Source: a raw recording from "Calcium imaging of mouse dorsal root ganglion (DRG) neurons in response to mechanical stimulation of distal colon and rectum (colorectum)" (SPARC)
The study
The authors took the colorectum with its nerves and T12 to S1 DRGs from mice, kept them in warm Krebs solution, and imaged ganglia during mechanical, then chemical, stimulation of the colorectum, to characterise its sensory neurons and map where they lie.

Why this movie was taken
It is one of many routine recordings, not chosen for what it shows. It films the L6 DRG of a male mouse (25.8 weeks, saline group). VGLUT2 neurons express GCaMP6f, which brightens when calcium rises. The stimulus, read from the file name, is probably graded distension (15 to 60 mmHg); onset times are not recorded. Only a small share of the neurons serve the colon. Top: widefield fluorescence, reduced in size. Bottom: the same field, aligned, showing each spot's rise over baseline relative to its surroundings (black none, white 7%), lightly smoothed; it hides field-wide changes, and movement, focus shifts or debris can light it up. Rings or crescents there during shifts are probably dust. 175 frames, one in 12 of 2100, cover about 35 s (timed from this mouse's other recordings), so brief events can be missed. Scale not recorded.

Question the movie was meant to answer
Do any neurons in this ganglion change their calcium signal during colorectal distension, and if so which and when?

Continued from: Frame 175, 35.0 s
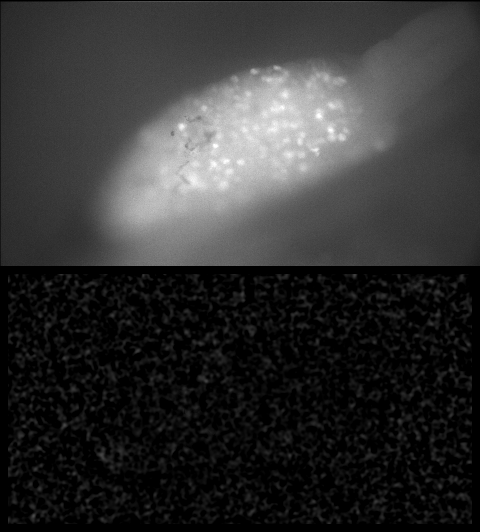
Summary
DRG neurons carry stretch signals from gut endings toward the spinal cord. Spikes reaching the soma open calcium channels and brighten GCaMP6f; pumps and exchangers then clear the calcium. Most of the visible VGLUT2 neurons stayed flat, as expected if few serve the colon.

The ganglion itself slid aside four times, at about 5.0 to 9.9, 11.3 to 16.2, 17.9 to 22.6 and 24.2 to 29.3 s, further each time. Other graded-distension recordings, in this mouse and in another, show slides on nearly the same schedule; the same ganglion's shear recording does not. The slides therefore probably mark the four pressure steps.

The first neuron rose by 0.8 s, before any slide, and faded almost to background by 13.1 s. The second, near the upper margin, fired short bursts from 5.4 to 15.5 s, was silent to 17.9 s, then fired longer, stronger bursts to about 30 s. The nerve-half neuron gave a small transient near 13.5 s, stayed high from 16.3 to 20.5 s, faded slowly to about 26 s and rose weakly near 29 s and again from 32 to 34 s. A soma beside the dark strands was raised from the start to about 19 s, then lost its signal by about 22 s. By 35.0 s the ganglion was quiet.

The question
Yes, probably one neuron responds to distension. The second became active within about half a second of each slide (5.4, 11.7, 18.1 and 24.7 s; bright at 7.6, 20.3 and 25.1 s) and fell silent or wound down after the last three ended. Its average rise was about 5% in the first two steps and 10 to 12% in the last two. If the first step is 15 mmHg, it is a low-threshold stretch afferent. In the same ganglion's shear recording it stayed flat. The nerve-half neuron (17.9 and about 33 s) clearly changes but does not follow the steps, and it was already active as the shear recording began. The first neuron (1.2 to 4.8 s) fired before the first slide. The soma beside the strands probably changed its calcium too, but not in step. Frames at 0.0 and 35.0 s show no convincing active soma. Pressure was not recorded, so the link to distension rests on the slides.

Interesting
The second neuron roughly doubled its signal between the second and third steps, yet paused within steps. Its ending may encode pressure, with wall contractions or intrinsic bursting adding the pauses. I am fairly confident of the link to the slides, less of the cause of the pauses. Logging pressure and wall movement, then blocking contractions with nifedipine while controlling for its effect on neuronal calcium channels, would test this.

The soma beside the strands lost about 8% of its brightness during the third step and began a faint recovery only after the last. It may be a tonically firing cell that slowed as the gut was stretched, or its change may be unrelated. Confidence is low, from one episode. Repeating the distension, and recording without any, would tell.

The first neuron faded over several seconds, whereas the second cleared its short bursts in about one. This could mean tapering spikes, slower calcium removal or different GCaMP6f levels. I am fairly sure of the difference, unsure of its cause. Evoking identical spike trains by nerve stimulation and comparing decays would test it.

